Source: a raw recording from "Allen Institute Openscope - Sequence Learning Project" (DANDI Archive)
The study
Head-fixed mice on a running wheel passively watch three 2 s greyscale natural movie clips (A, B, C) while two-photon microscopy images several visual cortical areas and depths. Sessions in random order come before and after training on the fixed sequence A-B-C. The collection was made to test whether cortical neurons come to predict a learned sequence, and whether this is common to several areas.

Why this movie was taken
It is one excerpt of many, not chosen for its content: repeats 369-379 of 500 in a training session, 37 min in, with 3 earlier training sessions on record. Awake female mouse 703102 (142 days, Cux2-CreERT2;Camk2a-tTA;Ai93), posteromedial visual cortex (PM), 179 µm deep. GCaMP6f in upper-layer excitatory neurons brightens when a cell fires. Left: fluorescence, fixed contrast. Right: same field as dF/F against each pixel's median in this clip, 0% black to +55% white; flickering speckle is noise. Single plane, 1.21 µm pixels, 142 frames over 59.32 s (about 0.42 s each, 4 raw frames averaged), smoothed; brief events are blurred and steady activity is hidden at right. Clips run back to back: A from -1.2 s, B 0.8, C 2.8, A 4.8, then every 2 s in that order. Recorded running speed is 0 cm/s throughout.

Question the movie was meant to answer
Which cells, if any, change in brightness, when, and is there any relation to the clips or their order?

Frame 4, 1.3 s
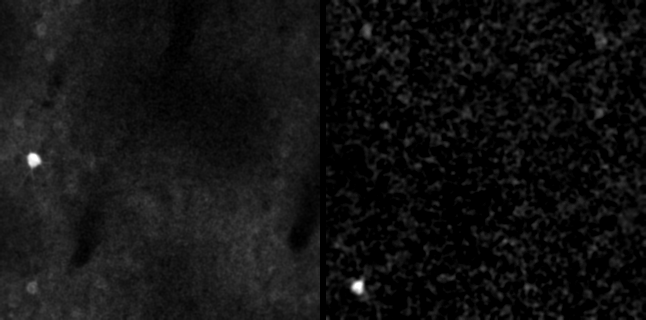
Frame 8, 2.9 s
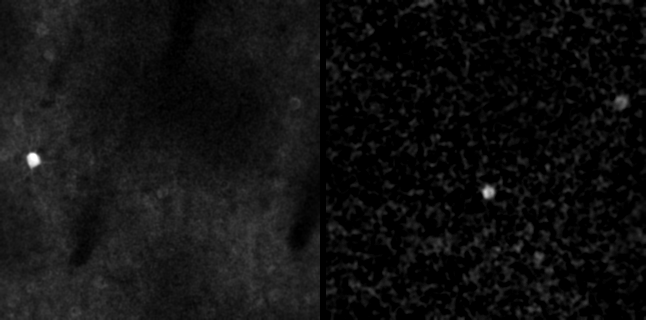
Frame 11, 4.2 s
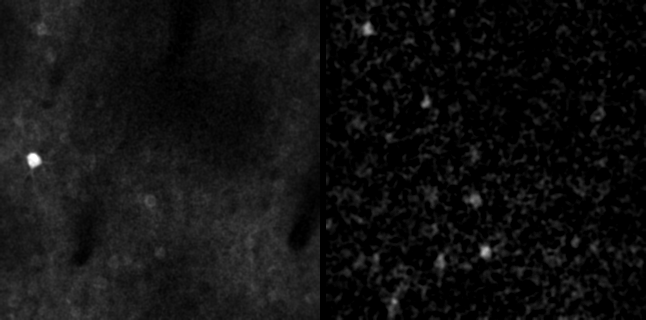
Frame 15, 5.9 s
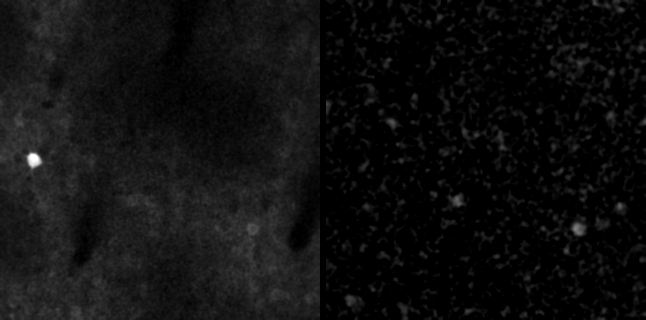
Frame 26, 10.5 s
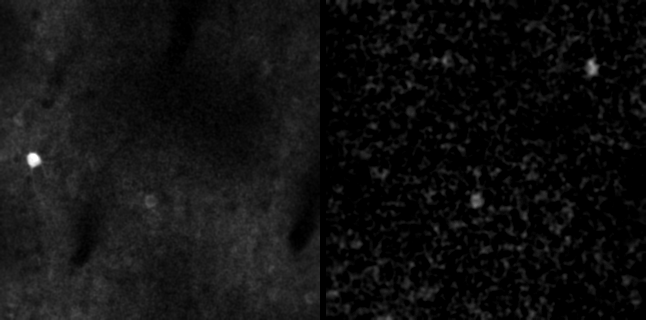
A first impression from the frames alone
Field-wide background seems to follow the 6 s cycle and is high at B's opening, when fewest somata fire. Seen by eye in the dF/F panels: diffuse background is relatively high in several frames from B's opening to C's start (1.3, 13.5, 25.2, 55.5 s, then 15.1, 26.9, 57.2 s). It is low from late C through late A (10.1, 23.6, 28.2, 30.3, 35.3, 48.8 s), even when individual somata are bright. The notes treat B's opening as a near-silent passage, yet the background suggests it is not an input-free one. The uneven part also seems to move: upper field at 1.3 and 55.5 s, lower or middle field at 2.9, 26.9 and 57.2 s. Established: neuropil signal pools axons and dendrites, so it can rise without local somatic spiking. Inference: B's opening may drive afferent or feedback axons while local cells are inhibited or untuned, with retinotopic structure. The main rival is screen light reaching the detector as clip luminance changes, which would also be locked to the cycle.

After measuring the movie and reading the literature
Stray light, not brain activity, as B opens
The whole picture brightened in all 10 openings of clip B, but it did so by about the same amount in dark and bright tissue and in vessels, and again in a different mouse's different brain area, so the glow is very probably stray light (most likely from the video screen) rather than nerve activity.

The tests that would settle the source, comparison with the brightness of each clip frame and with the other planes imaged together, could not be run. What follows shows light added evenly to the picture; that it comes from the screen is inferred.

The first reader saw the diffuse background of PM rise as clip B opens, when fewest cell bodies are active, and proposed driven axons among silent cells. The rise is real: 10 of 10 openings, locked to the 6 s cycle, and on the frames named.

It does not behave as calcium. Indicator light should scale with labelled tissue. Dark tissue gained 28 counts and bright tissue 24, a ratio of 0.87 (0.43-1.20), where any proportional signal predicts at least 1.73. Vessel pixels gained 25 counts. Two further movies of this mouse exclude proportionality as well; the AM movie does not alone, and two are uninformative. The time course within the clips nevertheless matches between this mouse's PM and another mouse's AM (r 0.94), and in the random-order session it follows whichever clip is shown and largely flattens on grey. PM of mouse 703100 shows no rise (4 of 10), and V1 a small one that cannot be separated cleanly. Stimulus light reaching the detector is a known hazard.

With the added light removed, neuropil is low in B's first 0.4 s (-2.3%), at its mean at 0.4-1.2 s (0.0±0.7%, positive in 5 of 10), and high at 1.2-2 s (+2.5%, 10 of 10). Somata stay low until 1.2 s (-3.2%, 0 of 10 positive), then rise. So the background is not high at B's opening, but neither is neuropil as depressed as the somata. This counts against reading the passage as wholly silent. Neuropil ran ahead of somata in most cycles of five movies, though not in AM (4 of 10). Slow somatic decay, signal from cells outside the field or imperfect removal of the light could explain it; none was tested.

The moving pattern is partly right. Single frames are unconvincing (z within ±1.0), but on average the lower field gains more in C and loses more in A, with the same sign in both other movies of this mouse, including random order before any training. That fits ordinary visual neuropil (known in V1), perhaps retinotopic, and needs no learned order.

Frame averaging and smoothing cannot produce the cycle; the dF/F display exaggerates it in dim tissue. The record is silent on all this in what was returned and no project paper was found. The result is an artefact and a caution: correct the background before reading neuropil timing in these recordings.

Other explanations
(a) Axonal or feedback drive raises the background at B's opening (first reader). As cause of the visible rise: about 3%, since gain does not grow with tissue brightness and corrected neuropil is average, not high. A weaker form survives: neuropil recovers before somata. In z units neuropil exceeds soma at B 0.4-1.2 s in 8/10 cycles here, 9/10 V1, 8/10 PM 703100, 9/11 early training, 5/7 random order, 4/10 AM. Longer somatic decay, spread from cells outside the field, scaling or imperfect leak removal could each give this; untested.
(b) Out-of-focus calcium in lumen. Would make lumen a fraction of bright tissue, not equal; about 2%.
(c) Brain motion or arousal locked to clips. Recorded running is 0 and counts are uniform; pupil and motion traces not available; about 2%. The bright frame at 10.9 s may be such an event.
(d) Haemodynamics: about 1%.
(e) Processing. See tried_and_rejected.
(f) Ordinary clip-locked neuropil calcium exists, mainly B 1.2-2 s to C, and tracks somata (r 0.76), but it is not the B-opening rise.

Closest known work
PMC9041195 (passages opened), nearest: stimulus light can interfere with two-photon detection and give light artefacts. Same kind of artefact; differs in hardware and preparation. Left as new: only that this excerpt set appears to carry it.
PMC5519560 (passages opened): visually driven neuropil in mouse V1, stronger and more reliable than somata. Same signal class as the corrected neuropil; differs in area and stimulus (gratings).
PMC10192216 (passages opened): earlier OpenScope dataset that subtracts neuropil from soma traces; other stimuli.
PMC7366664 (abstract only): natural-movie and retinotopically asymmetric motion responses in mouse V1 and higher areas; a lead only.
PMC10849505 (abstract only): sequence learning in V1 two-photon imaging; no leak claim seen.

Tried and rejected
First script failed on an import, rerun. Vessel subtraction is biased by clipping, so a pixel-intensity regression on almost unclipped pixels was preferred; its slope does not depend on the assumed zero. Right-panel speckle rejected as a calcium measure: it mixes both terms and divides by local brightness. Processing: averaging 4 raw frames, smoothing and excerpting blur timing to 0.42 s but have no 6 s period and cannot create a rise in 10 of 10 B clips; the dF/F display makes equal added counts look larger in dim tissue; the display floor makes lumen changes too small, not too large. Unavailable: clip luminance, all 500 repeats, other planes, pupil.

